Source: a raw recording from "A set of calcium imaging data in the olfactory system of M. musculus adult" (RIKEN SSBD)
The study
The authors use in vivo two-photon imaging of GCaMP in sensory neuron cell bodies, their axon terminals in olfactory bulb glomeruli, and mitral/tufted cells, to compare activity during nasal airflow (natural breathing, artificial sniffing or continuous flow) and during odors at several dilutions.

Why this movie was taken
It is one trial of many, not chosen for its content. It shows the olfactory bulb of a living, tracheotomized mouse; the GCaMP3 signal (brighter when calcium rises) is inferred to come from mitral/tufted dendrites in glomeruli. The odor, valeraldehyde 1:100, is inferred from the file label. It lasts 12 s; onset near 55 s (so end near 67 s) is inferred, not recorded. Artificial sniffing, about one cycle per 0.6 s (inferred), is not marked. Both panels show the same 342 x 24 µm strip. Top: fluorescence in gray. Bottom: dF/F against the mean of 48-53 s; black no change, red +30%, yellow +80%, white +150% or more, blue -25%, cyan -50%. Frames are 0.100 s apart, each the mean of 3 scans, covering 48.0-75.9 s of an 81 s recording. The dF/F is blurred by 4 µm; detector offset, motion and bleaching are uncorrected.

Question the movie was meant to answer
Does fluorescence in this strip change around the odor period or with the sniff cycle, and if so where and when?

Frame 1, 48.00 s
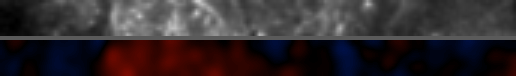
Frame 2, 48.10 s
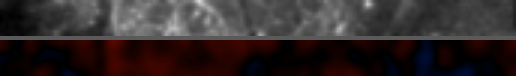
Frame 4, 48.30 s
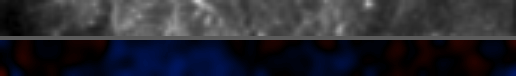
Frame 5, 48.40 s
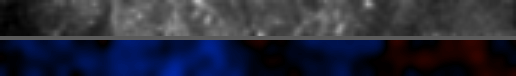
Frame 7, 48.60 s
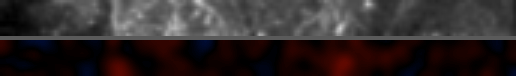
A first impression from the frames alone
Strength of the pre-odor rhythm does not predict the odor response. Seen: the bright and dimmer glomeruli cycle about equally before odor (about ±10%) and the second domain least (about ±5%). During the odor the second domain's core reaches about +80%, the dimmer glomerulus up to about +50%, and the bright one mainly keeps its rhythm. Established: other work shows that some receptor neurons respond to airflow as well as odor. Inference: airflow sensitivity and odor tuning may be separate receptor properties, so a glomerulus could report mainly sniff timing while its neighbour reports odor identity.

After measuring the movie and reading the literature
Sniff rhythm and odor response ranked differently
In one small strip of mouse olfactory bulb, the spot that pulsed least with the sniff rhythm before odor responded most to the odor in 4 of 4 trials, but three spots and one odor are too few to make this a rule.

The decisive tests cannot be run here: no movie has nasal flow stopped, odorless air, another odor or other glomeruli. What follows is a reproducible difference between three domains, with its cause untested.

Each glomerulus in the mouse olfactory bulb collects input from sensory neurons carrying one receptor type. Elsewhere such neurons are known to respond to air movement as well as odor. Does a glomerulus that pulses strongly with each sniff also respond strongly to an odor?

Here it need not. Before odor, the dimmer left glomerulus pulses by 7.6%, the bright one by 6.4% and the core of the second domain by 3.6%, all on the expected 0.6 s cycle. During valeraldehyde the core rises by 36% on average, the dimmer glomerulus by 19% and the bright one by 7%. The core is least rhythmic and most odor-responsive in 4 of 4 movies, and for all 500 shifted borders tried in each. Odor response divided by rhythm, which cancels domain brightness, is 10-11.5 for the core, 2.5-3.5 for the dimmer and 1.1-2.5 for the bright glomerulus. Lateral motion, spill and frame averaging cannot easily explain this. Indicator nonlinearity could change the amounts.

Several measurements limit the claim. The dimmer glomerulus is strong in both measures, so one of three pairs follows a positive relation. Over all columns of the strip the correlation is positive, 0.56-0.65, because both signals occur only in glomeruli. The bright glomerulus does respond slightly. After odor, the dimmer and bright domains exchange rank in rhythm. Three domains and one selective odor would often show a mismatch.

The interpretation is therefore partly supported. Separate airflow and odor sensitivities fit, but bulb circuits may set the gains, and residual odor could feed the rhythm.

Timing gives a mixed result. During odor the dimmer glomerulus's cycle advances by 25-43 degrees relative to the bright one in 4 of 4 movies. The core, though most strongly driven, shows no detectable shift in any of the 4, and in one movie the dimmer glomerulus does not fully revert. Without a sniff trace, which domain moves in absolute time is unknown.

The probable source, Iwata and colleagues 2017, could not be read (title). The nearest work opened is a rat study in which units with flow-dependent odor responses were not systematically those with flow-dependent spontaneous activity. What remains new is a rank reversal in one imaged field. It is real, ordinary in kind and worth testing across many glomeruli and odors with flow-off controls.

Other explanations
1. Brightness or detector offset distorts dF/F. The odor/rhythm ratio cancels the denominator and still differs; in absolute units the core is also least rhythmic and most odor-driven, 4 of 4. 3%.

2. Motion or focus. Sniff-frequency x-shift is 0.02-0.03 of a two-micron pixel, y-shift below 0.01; frame shifts reach 0.94 pixel. Motion out of the plane is unmeasured. 3%.

3. Optical spill. The valley between bright and core has a rhythm near 1%. Shared neuropil light could dilute domains unequally but not easily reverse ranks. 5%.

4. Bulb circuits (inhibition, external tufted bursting, normalization) set the gains. Not excluded, since the signal is inferred to be postsynaptic. About 40%.

5. The pre-odor rhythm is residual odor rather than mechanics. Not excluded without flow-only controls; the dimmer domain's rhythm falls after odor (7.6 to 4.4%) with an undershoot, so it can be altered by odor history. About 15%.

6. GCaMP3 nonlinearity. It could inflate the core's odor/rhythm ratio (weak signals at low calcium under-reported); the core's rhythm tripling on an elevated baseline is compatible with this. It changes amounts and might change rank. About 10%.

7. Projection, averaging, excerpting. Averaging 3 scans keeps 95.5% of a 1.67 Hz wave, equally in all domains. The 4 um blur is small beside 30-72 um domains. Border choice does not matter. The baseline window sets dF/F zero but not a fitted amplitude. The 24 um strip may catch only part of each glomerulus, and the excerpt omits the first 48 s; these limit generality. 3%.

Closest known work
PMC3027679 (nearest; opened, passages read): rat mitral/tufted units with artificial nasal flow. Deodorized air entrains units, and units whose odor response changed with flow were 'not systematically' those whose spontaneous activity changed with flow. Same: partial separation of airflow and odor effects. Different: single-unit firing and flow rate. Left as new: rank reversal between three imaged domains in one field, 4 of 4 trials.

PMC13116878 (opened, passages read): reviews glomerulus-specific airflow amplitudes. No comparison with odor gain in those passages.

PMC3610170 (opened, passages read): GCaMP2 mitral/tufted imaging; sniff bursts modulate responding and non-responding areas even in clean air, with 1% ethyl valeraldehyde shown. Wide field, not ranked.

PMC7378796 (opened, passages read): sniff-locking of sensory and mitral/tufted neurons; no amplitude relation in those passages.

PMC6597857 (opened, passages read): clean-air responses in 22/231 superficial tufted and 0/89 mitral cells.

PMC4299258: not in the open collection, not read.

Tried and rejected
A check failed on a library option and was redone. Rejected: a strip-wide lack of relation (correlation is positive); the bright glomerulus as a non-responder (small response); a phase advance as a general mark of odor drive (core 0 of 4); brightness, lateral motion, spill and border choice as main causes. Searches ran out at a check.

